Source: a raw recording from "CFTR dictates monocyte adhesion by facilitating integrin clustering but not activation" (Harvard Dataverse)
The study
The authors ask how CFTR, the channel mutated in cystic fibrosis, affects monocyte adhesion and the integrins involved.

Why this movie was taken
It is one of many fields recorded on three days, with or without the chemokine CCL2 and with 0, 10 or 50 µM CFTR inhibitor, to compare monocyte behaviour under flow. Here CCL2 is present and cells were treated with 50 µM inhibitor (compound and timing not recorded); no addition during the movie is recorded. The paper describes a chamber coated with P-selectin and ICAM-1. The cell source is not recorded for this assay; other folders use human blood monocytes. Images are unlabelled transmitted light with DIC-like relief, so integrins cannot be seen. A dark band at the top or bottom appears to be the channel wall. Flow runs right to left (inferred from motion); shear stress and time since flow began are unknown. 512 x 512 px, about 0.97 µm per pixel (inferred); 200 frames, 0.3 s apart, 0 to 59.7 s (every third raw frame; rate from the authors' sheets), with no registration or shading correction. Cell density differs between fields.

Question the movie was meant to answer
How do monocytes treated with CFTR inhibitor move on, or attach to, the coated surface under flow when CCL2 is present?

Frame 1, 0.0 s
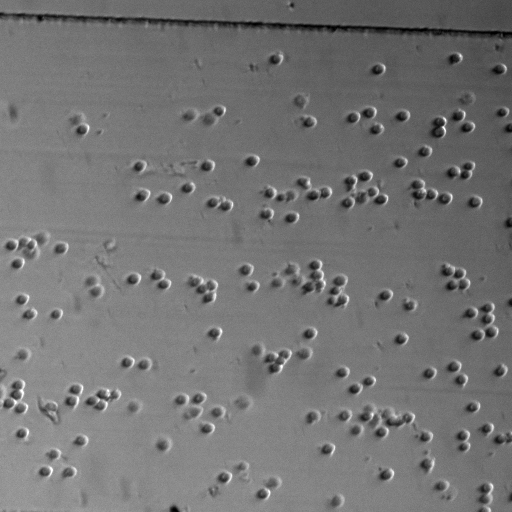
Monocytes leave the blood by a sequence of adhesive steps. P-selectin binds PSGL-1 on the cell's microvilli through bonds that form and break quickly, so flow can roll the cell along. CCL2, acting through CCR2, then signals integrins such as LFA-1 and Mac-1 to extend and grip ICAM-1, which can turn rolling into arrest. This chamber reduces the vessel wall to those two ligands plus chemokine, and the experiment asks whether cells treated with a CFTR inhibitor still make that transition. One field alone cannot separate the drug's effect from CCL2's.

Well over a hundred cells are at or near the coated surface, most of them compact and round with a sharp outline. They have therefore not visibly spread, though a round cell could be rolling, firmly held or merely settled, and a single frame cannot tell these apart. Many sit in pairs or small groups, perhaps because held cells capture others or shelter them from flow, or because they arrived as aggregates. Paler, blurred cells are probably out of the focal plane, some perhaps perched on neighbours. One irregular, elongated body on the left might be a spread cell or debris. The coming frames must show which cells resist the flow; integrin state remains an inference.

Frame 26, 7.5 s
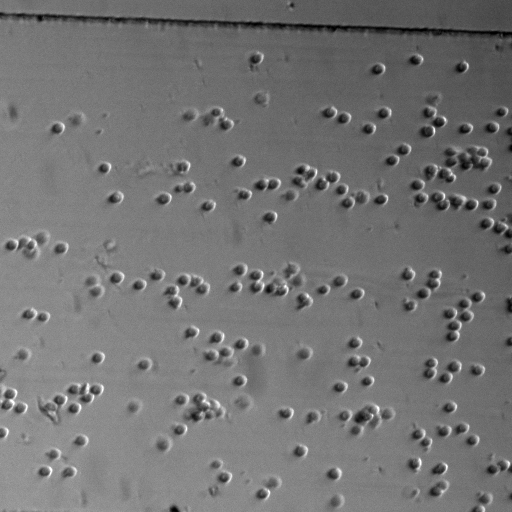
Selectin-like rolling dominates this interval: many cells stay near the surface and creep downstream at roughly 2–6 µm/s, keeping their rounded shape. That is far slower than the occasional clump that crosses much of the same distance in about a second. Such slow motion suggests P-selectin–PSGL-1 bonds forming in front as others break behind, although rotation is not resolved.

Other cells hold still while neighbours leave, so a resisting population exists despite the inhibitor. Integrin–ICAM-1 binding could hold them, but seven seconds cannot exclude long selectin-mediated pauses. Groups are dynamic too: small chains roll, rearrange and split, and several rolling cells leave two paler companions behind. One fast clump reaches a stationary group and overlaps it, perhaps caught by cell–cell contact, though it may only be passing. More cells also enter from upstream.

The paler cells need a correction: most stay put after their neighbours roll away, so those are not perched on them and are probably attached directly.

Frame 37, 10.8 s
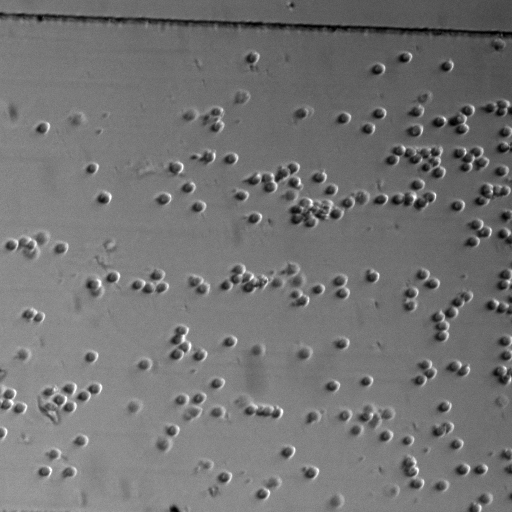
Brief tethering of fast-moving aggregates now stands out against continued slow rolling. Upstream, a crowded cluster divides: part slides ahead within about a second, then slows to near-rolling speed beside a lingering pair. Lower in the field, other newcomers meet a single rolling cell and move on with it as a row of four. Three cells pause for about 0.6 s near a pale, fixed cell, then most leave. This stop-and-go fits short-lived P-selectin–PSGL-1 bonds, perhaps helped by cell–cell contact or shelter from flow.

The overlapping clump seen at 7.5 s largely clears its group by 8.1 s, so that meeting was mostly passage rather than capture. A larger aggregate has just arrived mid-field; its fate is open.

Isolated cells keep rolling at about 3–5 µm/s, while several cells near the elongated body and elsewhere still do not move. Their persistence makes firm attachment more plausible, without identifying an integrin.

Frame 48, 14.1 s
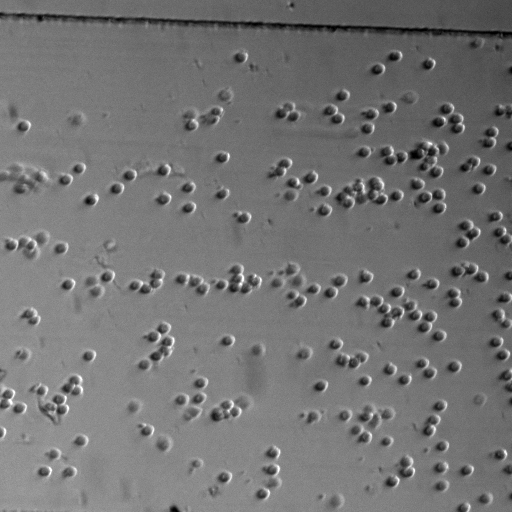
The large mid-field aggregate tethers repeatedly but never arrests. It is carried about 280 µm downstream, slowing to roughly 30–40 µm/s twice and moving at 100 µm/s or more in between, and is now leaving the field. Each slowdown probably reflects a few cells engaging P-selectin, or brushing against attached cells, before the drag on the whole mass breaks those contacts. A few cells in its wake now roll slowly, probably shed from it, so aggregates may deliver rolling cells to the surface.

Two cells in its path pass a useful test: both remain at the same positions after it sweeps over them. That favours firm attachment over a weak pause, consistent with integrin–ICAM-1 binding despite the inhibitor.

Smaller groups fare differently. One newcomer clump slows from about 40 µm/s to almost no movement, others join a slowly rolling upstream chain, and the row of four folds into a compact cluster. Cell–cell contact may aid this slowing, but lasting arrest is not yet shown.

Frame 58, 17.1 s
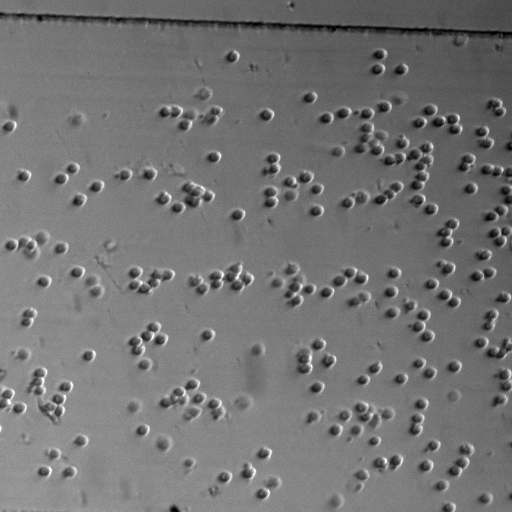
The aggregates now come apart along their path, in the way expected when cells on one mass tether unequally to the surface. The mid-field clump of about a dozen lingers near 20 µm/s, slides at close to 90 µm/s, slows again, then advances once more, covering roughly 160 µm in 3 s. It appears to leave a row of slow cells and then a pair behind, reaching a downstream group much reduced. Cells with enough P-selectin–PSGL-1 bonds probably keep rolling while drag peels the rest away, which strengthens the earlier idea that aggregates deliver rolling cells. A second crowded cluster likewise stretches, leaving a slow chain behind its front.

Where the first clump lingered, a pale cell is exposed and then stays fixed, so attached cells may help slow passing groups; chance overlap is possible.

Single cells mostly roll at 1–6 µm/s, much as before. Several others have held position throughout, still round, so firm attachment shows no visible progression to spreading.

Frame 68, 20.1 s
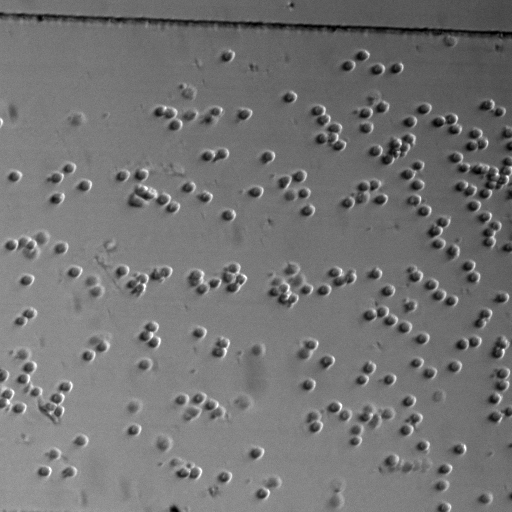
Release and recapture is the clearest event here. Around 18 s a pair of cells breaks away from a small slow group and is carried at roughly 75 µm/s, then slows to about 25 and finally 15 µm/s after crossing a pale, fixed cell. The pair probably lost its P-selectin–PSGL-1 bonds and regained them, though contact with the fixed cell may have provided the first brake; this modestly supports the earlier idea that attached cells slow passing ones.

Clusters keep fragmenting. The downstream group that received the mid-field clump creeps on at about 16 µm/s as a tight, overlapping mass. Singles mostly move at 1–6 µm/s. A dense new aggregate has just entered upstream; its fate is open.

Elsewhere, cells roll past neighbours that do not move at all, so nearby cells under similar flow differ in adhesion. Three rollers are now braking progressively toward a stop. One mid-field cell rolled at about 5–6 µm/s in the first seconds, passed a held cell and has fallen to about 0.5 µm/s; two others drop from 2–6 µm/s to below 1 µm/s. Gradual braking is what growing integrin–ICAM-1 binding should produce, though it could still be slow selectin rolling.

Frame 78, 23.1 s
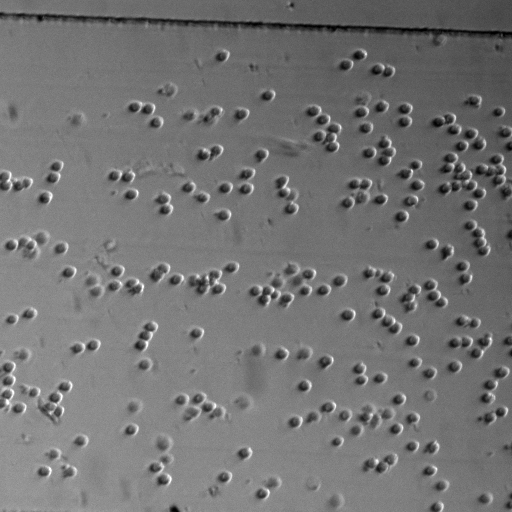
Aggregates are now removing rolling cells as well as delivering them, while the first rollers come to a halt. A dense newcomer meets a slowly rolling chain and advances with it at about 30 µm/s until 22.2 s. It then breaks free, apparently crossing about 140 µm in 0.3 s, and at least two chain cells vanish with it. Drag on the combined mass probably outweighed their P-selectin–PSGL-1 bonds, helped by cell–cell contact. One cell from the chain is only displaced and stays near the surface.

Capture continues elsewhere. A blurred, apparently fast row beside a rolling cell becomes a compact group by 20.7 s, then creeps at about 5 µm/s. The dense aggregate left open at 20.1 s loosens into slow rollers. Several pale cells also move at 5–8 µm/s, so paleness does not identify firm attachment.

Near the wall, a cell that has rolled in at about 5 µm/s reaches a held cell at 21.0 s and stops against it; lodging on that neighbour or new integrin bonds could explain this. The mid-field roller that was braking now moves no more than about 0.1 µm/s. Both have paused only for seconds, but both look like rolling passing into arrest.

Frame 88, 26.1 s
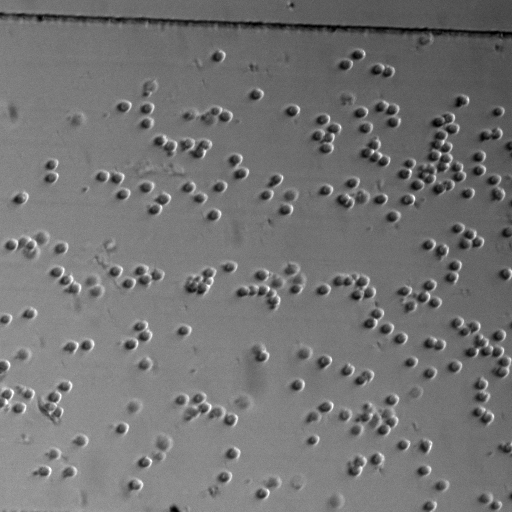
Capture of fast cells by rolling ones is clearest here. A motion-blurred cluster at 23.1 s reaches a rolling pair by 23.7 s and slows sharply. The combined group then advances at about 9 µm/s, unrolling into a loose row by 26.1 s. The pair probably braked the newcomers by cell–cell contact, giving P-selectin–PSGL-1 bonds time to form.

A brake is not always needed: one cell of a pair jumps about 20 µm between 24.6 and 25.2 s, then rolls at about 5 µm/s with no neighbour touching it. Surface bonds alone can therefore probably recapture a released cell, which qualifies the earlier emphasis on fixed cells.

Upstream, the crowded cluster compacts, moves at 8–10 µm/s and gains cells from behind without breaking free. Two former rollers now stay put: the wall-side cell has not left its held neighbour since 21.0 s, and the mid-field cell is stationary. A third that was rolling at about 6 µm/s at 16–18 s has slowed to about 0.2 µm/s. Rolling therefore does pass into arrest here, as expected of integrins engaging ICAM-1, though integrins are not seen. Another roller has just met a pale, fixed cell; whether it stops is open.

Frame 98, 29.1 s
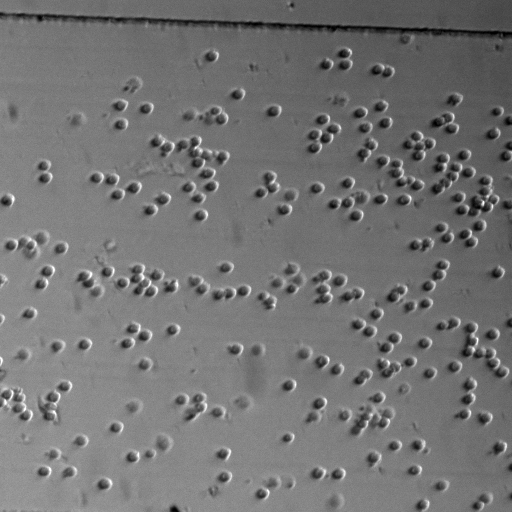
Release followed by rapid recapture is now clear in single cells, which is how rolling behaves when few bonds carry each cell. An isolated roller is caught mid-jump at 26.7 s, having covered about 25 µm by 27.0 s, then rolls at roughly 3–5 µm/s with no neighbour touching it. This supports the idea that P-selectin–PSGL-1 bonds can reform without a cellular brake.

The roller that met a pale, fixed cell at 26.1 s did not stop: it cleared that cell within 0.6 s, then crept on at about 3 µm/s. Contact with a held cell is therefore not sufficient for arrest. Other rollers do stop: one comes to rest against a small held group around 27 s, while the two that stopped by about 21 s, near the wall and mid-field, have now stayed put for some 8 s through continued flow.

Aggregates behave as before. A tight clump slides out of the crowded upstream cluster at about 30–50 µm/s, then unrolls into a slow row around a held cell. A dense newcomer appears by 28.2 s and slows to about 14 µm/s among rollers.

Several pairs and singles remain fixed and round.

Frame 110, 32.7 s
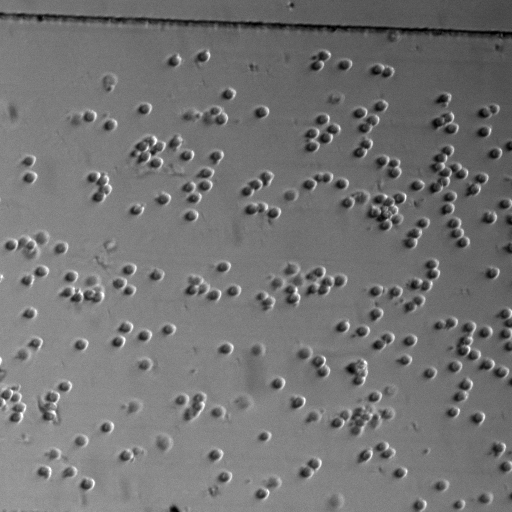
Aggregates meet slow or held cells and are braked, but only partly. The dense upstream cluster drifts at about 30 µm/s, drops to roughly 14 µm/s while overlapping a rolling chain, then advances faster until 32.1 s. It then slows to near 6 µm/s, packed around one unmoving cell and another creeping at about 1 µm/s. Those cells were there beforehand, so cell–cell contact or shelter probably helped P-selectin–PSGL-1 bonds catch up with drag. Whether the mass stays is open.

Single cells, by contrast, can brake to a stop. At the upstream edge a roller with no neighbour within about 20 µm falls from 3.4 µm/s at 26 s to 0.5 µm/s by 30 s and about 0.1 µm/s by 32 s. With no cell to lodge against, strengthening bonds to the surface are the simplest explanation, as expected if CCL2-signalled integrins engage ICAM-1. A second roller, in a loose group, stops over the same seconds.

Touching a firmly held cell is still not enough for capture. Near the wall, a cell beside the held pair at 32.1 s has left by 32.7 s, although that pair includes the roller that lodged there at 21.0 s, and the pair does not move.

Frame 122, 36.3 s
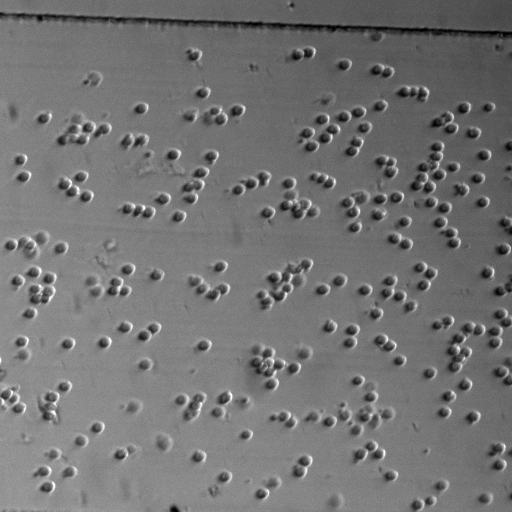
Breakaway, partial braking and shedding repeat in three aggregates. The dense upstream mass does not stay with the cells it packed around: it pulls off at about 50 µm/s or more, while one of them remains unmoved and the other creeps at about 1 µm/s. It slows from about 35–40 to 5 µm/s beside a pale, fixed cell. A clump lower down and one farther downstream likewise surge to roughly 45–50 µm/s, then drop to 15–25 µm/s around pale, fixed cells. This supports attached cells acting as partial brakes, probably giving P-selectin–PSGL-1 bonds time to form, though chance overlap remains possible. The lower clump also appears to sweep up a rolling pair.

Shedding continues: the downstream clump leaves a slow pair behind. A cell left by the upstream mass slows beside a fixed cell and barely moves from 35.1 to 36.3 s, making it a candidate for capture, but this is too brief to call arrest.

The earlier stops are firmer: the isolated roller at the upstream edge shifts less than 0.5 µm in this interval, and the cell lodged near the wall has held for 15 s. Other singles mostly roll at 1–6 µm/s; many held cells remain round.

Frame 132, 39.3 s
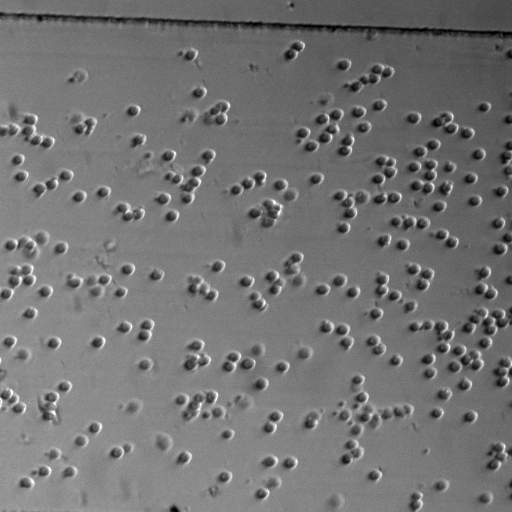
Rolling, sudden release and quick recapture continue, and held cells now serve as brakes and pivots. Near the wall, a short row creeps until 36.6 s, jumps about 30 µm within 0.3 s and swings in beside the fixed pair described at 32.7 s, then slides past it at roughly 10 µm/s. Contact there slows cells without stopping them, and the pair does not move. Elsewhere, a cell swings around a stationary partner, so touching a firmly attached cell need not immobilise its neighbour.

One rough-surfaced roller is caught in motion blur at 36.9 s, jumps about 35 µm by 37.2 s, then continues at only 13–15 µm/s, as expected if few P-selectin–PSGL-1 bonds carry each cell. The tight group it approached slides on by 39.3 s, leaving a pale cell fixed.

The dense mid-field mass breaks up: its leading part slows about 60 µm downstream while others trail as slow rollers. Fast new aggregates are already decelerating upstream. Held cells remain round, and the rollers that stopped between 21 and 32 s have not resumed, so their stops now far outlast the fractions of a second over which rollers release and rebind.

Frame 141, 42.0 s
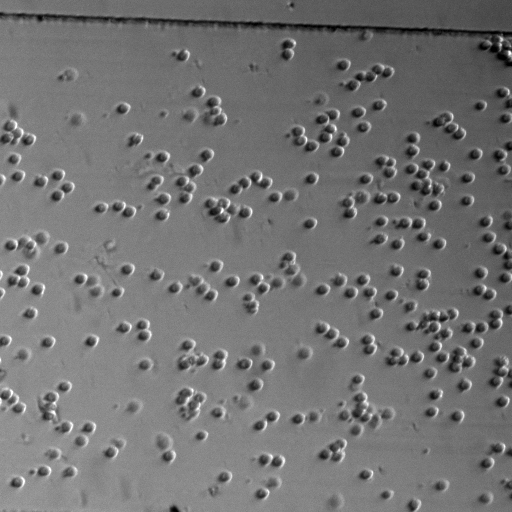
Aggregates release and are recaptured within fractions of a second, and several do so almost together. Between 40.8 and 41.4 s a mid-field clump lurches roughly 30 µm and stretches out. A trailing row slides at about 80 µm/s onto a group containing fixed cells, then folds into it, exposing a pale cell that stays put. An upstream cluster slides about 25 µm, then slows among rollers to a few µm/s. Nearby singles do not speed up, so a general flow surge is unlikely; drag on large masses probably overcame their few P-selectin–PSGL-1 bonds.

Rebinding still needs no partner: by 40.2 s one cell, probably from a chain about 30 µm upstream, has jumped to open surface, where it rolls at about 2 µm/s.

Near the wall, a row beside the fixed pair now creeps at only 1–2 µm/s, so braking there is stronger than at 39.3 s but still not arrest. The pair itself, including the roller that lodged there at 21.0 s, stays put, and so does the roller that stopped alone at the upstream edge. Held cells remain round, and a new aggregate has just entered near the wall.

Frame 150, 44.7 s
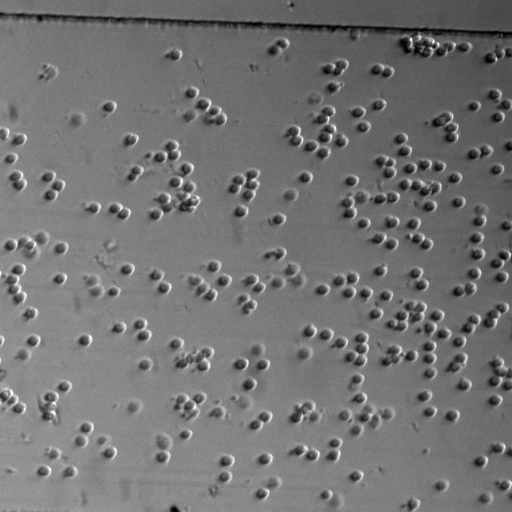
Contact with held cells keeps giving way to drag, so most of these stops behave as brakes rather than integrin-mediated arrest. The row braked near the wall at 42.0 s breaks away late in the interval: its cells slide about 25 µm and bunch around a cell ahead that itself creeps at well under 1 µm/s, while the fixed pair stays put. Lower down, a clump leaves a group, exposing several fixed pale cells, then slows about 50 µm downstream at another pale cell that has not moved. Mid-field, a cluster creeps at roughly 7 µm/s until 43.8 s, then surges about 30 µm into a loose group, probably as its last load-bearing P-selectin–PSGL-1 bonds failed.

Pauses can also end without a collision. Another pair near the wall barely moves until 43.8 s, then tips and slides downstream. More tellingly, a single cell that had stood still since about 31 s rolls on again after 42.9 s, so even a 12 s stop can be reversible.

The new wall-side aggregate advances unevenly, averaging about 30 µm/s, and draws out a trailing row. Singles mostly roll at 1–6 µm/s. Other cells remain held and round, among them rollers that stopped 11–23 s ago.

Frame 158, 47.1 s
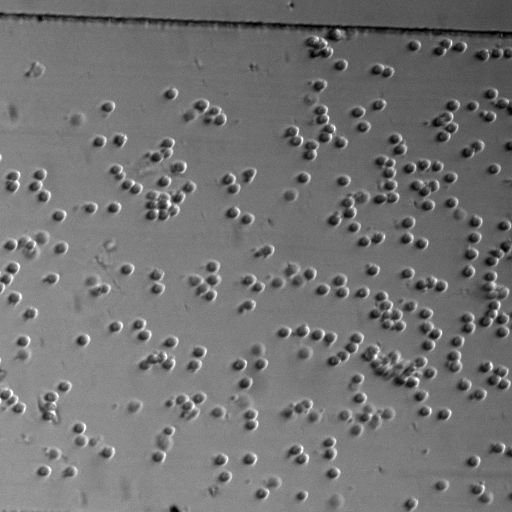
Two aggregates surge and are then braked, which again shows adhesion that yields to drag on a large mass and quickly re-forms. A dense clump enters low on the upstream side, lunges about 40 µm between 45.9 and 46.2 s, then reaches a slowly rolling group by 46.8 s. There it stretches into a band and barely advances by 47.1 s, probably because leading cells are slowed by neighbours and P-selectin–PSGL-1 bonds while trailing cells pile up behind. Whether the band stays is open. At least one cell in its path remains in place after it passes, so that cell resists more strongly than the mass.

The wall-side aggregate similarly jumps about 45 µm, then slows to roughly 20–25 µm/s, leaving a few slow cells behind. The nearby fixed pair does not move.

Farther downstream, a loose group folds into a tight raft. Isolated cells mostly roll at 1–5 µm/s. Held cells remain round, and the rollers seen to stop at 21–32 s, including one that stopped with no neighbour near it, are still in place, as firm integrin-like attachment would predict.

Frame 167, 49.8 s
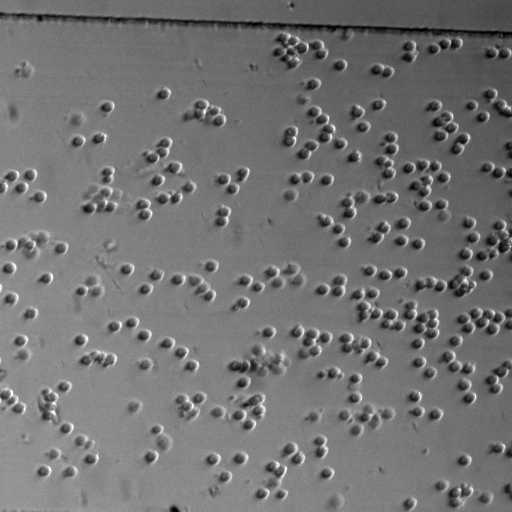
Adhesion fails and recovers again in the band left open at 47.1 s, so it was braked rather than captured. The mass holds until 47.4 s, travels about 100 µm by 48.0 s, then slows to a few µm/s among slow cells. By 49.8 s its front cells remain sharp while its rear is motion-blurred, suggesting that leading cells carry load through P-selectin–PSGL-1 bonds or neighbours as trailing cells pile into them. Several cells stay upstream where it paused, probably shed from it, and a pale cell at the new site is not displaced.

The raft farther downstream also pauses, then lurches about 20 µm, leaving a slow pair. A small row slides at 30–40 µm/s onto another slow group. Near the wall, by contrast, the aggregate slows to about 10 µm/s and opens into a flatter raft, perhaps giving more cells surface contact.

One cell apparently leaves a nearly stationary group and reappears about 30 µm ahead, while its companions stay. Held cells remain round, and single rollers that stopped earlier keep their places, in contrast to these masses, whose stops last only seconds.

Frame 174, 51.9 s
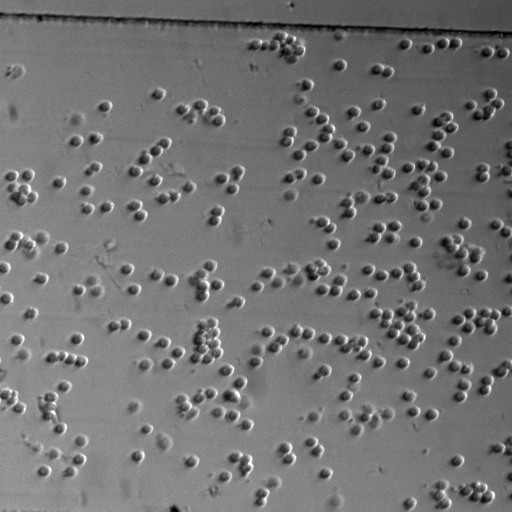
Staggered braking now reshapes the band followed since 47.1 s. Its front moves on at about 30 µm/s, barely advances after 51.0 s, and by 51.9 s the trailing cells have closed up behind it into a compact raft across the flow. Leading cells probably carry the load through P-selectin–PSGL-1 bonds while drag pushes the rest into them, as suspected at 49.8 s. The pale cell beneath the band stays put once exposed, so it is held more firmly.

A clump from the crowded upstream group travels about 140 µm by 51.3 s, then nearly stops for 0.6 s beside pale, fixed cells; whether it stays is open. Farther downstream another clump covers about 80 µm, leaving slow rollers behind. The wall-side aggregate gathers trailing cells while a few slip ahead, and the fixed pair nearby does not move.

Singles mostly roll at 1–5 µm/s. Several isolated cells remain held and round, including the upstream-edge roller that braked to a stop around 30 s, so arrest there has now lasted about 20 s.

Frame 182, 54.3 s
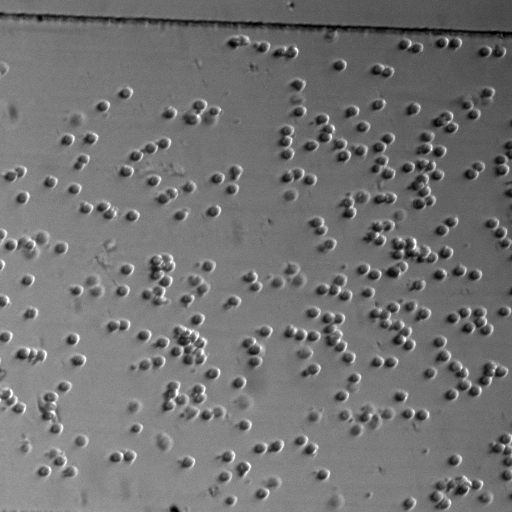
Adhesion fails and recovers again in the clump left open at 51.9 s, so its pause was braking. It creeps off the pale, fixed cells by 52.8 s, then covers roughly 125 µm in 0.6 s, or about 200 µm/s. That suggests most of its P-selectin–PSGL-1 bonds had broken, yet it is less than half the speed of the mass that broke free at 22.5 s, so it was probably still interacting with the surface or its neighbours. It reaches a slow group by 53.4 s and has slowed below about 10 µm/s by 54.3 s. That group is carried forward too, probably pushed by contact, exposing two more pale cells; neither these nor the cells first paused upon shift.

The compact raft meanwhile creeps at only 5–8 µm/s, so many load-bearing cells can keep a mass rolling steadily for a while. The wall-side aggregate draws into a row and loses several cells after 53.4 s, probably swept away.

One isolated cell jumps about 25 µm between 52.8 and 53.4 s, then nearly stops without a neighbour, but this is too brief to call arrest. In a small held group, a cell that lodged there around 27 s apparently comes away, so arrest can fail even after 25 s. The fixed pair near the wall stays round and unmoved.

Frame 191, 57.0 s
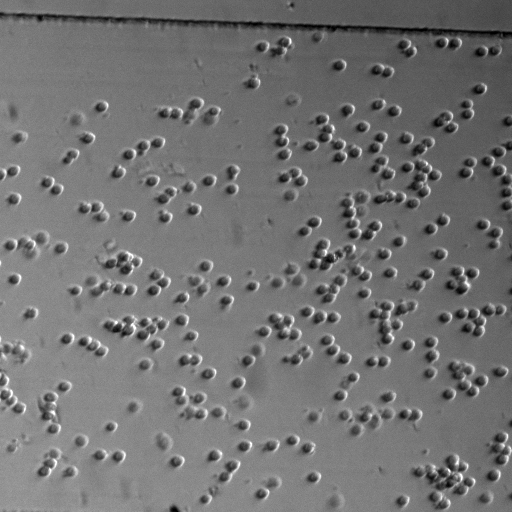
Adhesion fails and recovers again in a dense upstream clump, while rolling cells catch fast newcomers. The clump slides about 60 µm between 54.6 and 55.8 s, sweeping against the cells ahead, then nearly stops and only creeps by 57.0 s. Drag probably outran its P-selectin–PSGL-1 bonds until surface and cell–cell contacts caught up. A farther-downstream mass stretches along the flow over about 50 µm, probably because its cells are held unequally.

Newcomers at the upstream edge reach a slow pair and fold around it into a compact group by 56.4 s, then move at only about 8 µm/s. A much larger aggregate now packs onto a slow group low upstream; its fate is open.

One isolated cell jumps about 30 µm after 55.2 s, then rolls at roughly 3 µm/s. Near the wall, a cell left from the disrupted row barely moves for 2.7 s, making it a candidate for capture but not proof of arrest. Held pairs and pale cells remain unmoved.

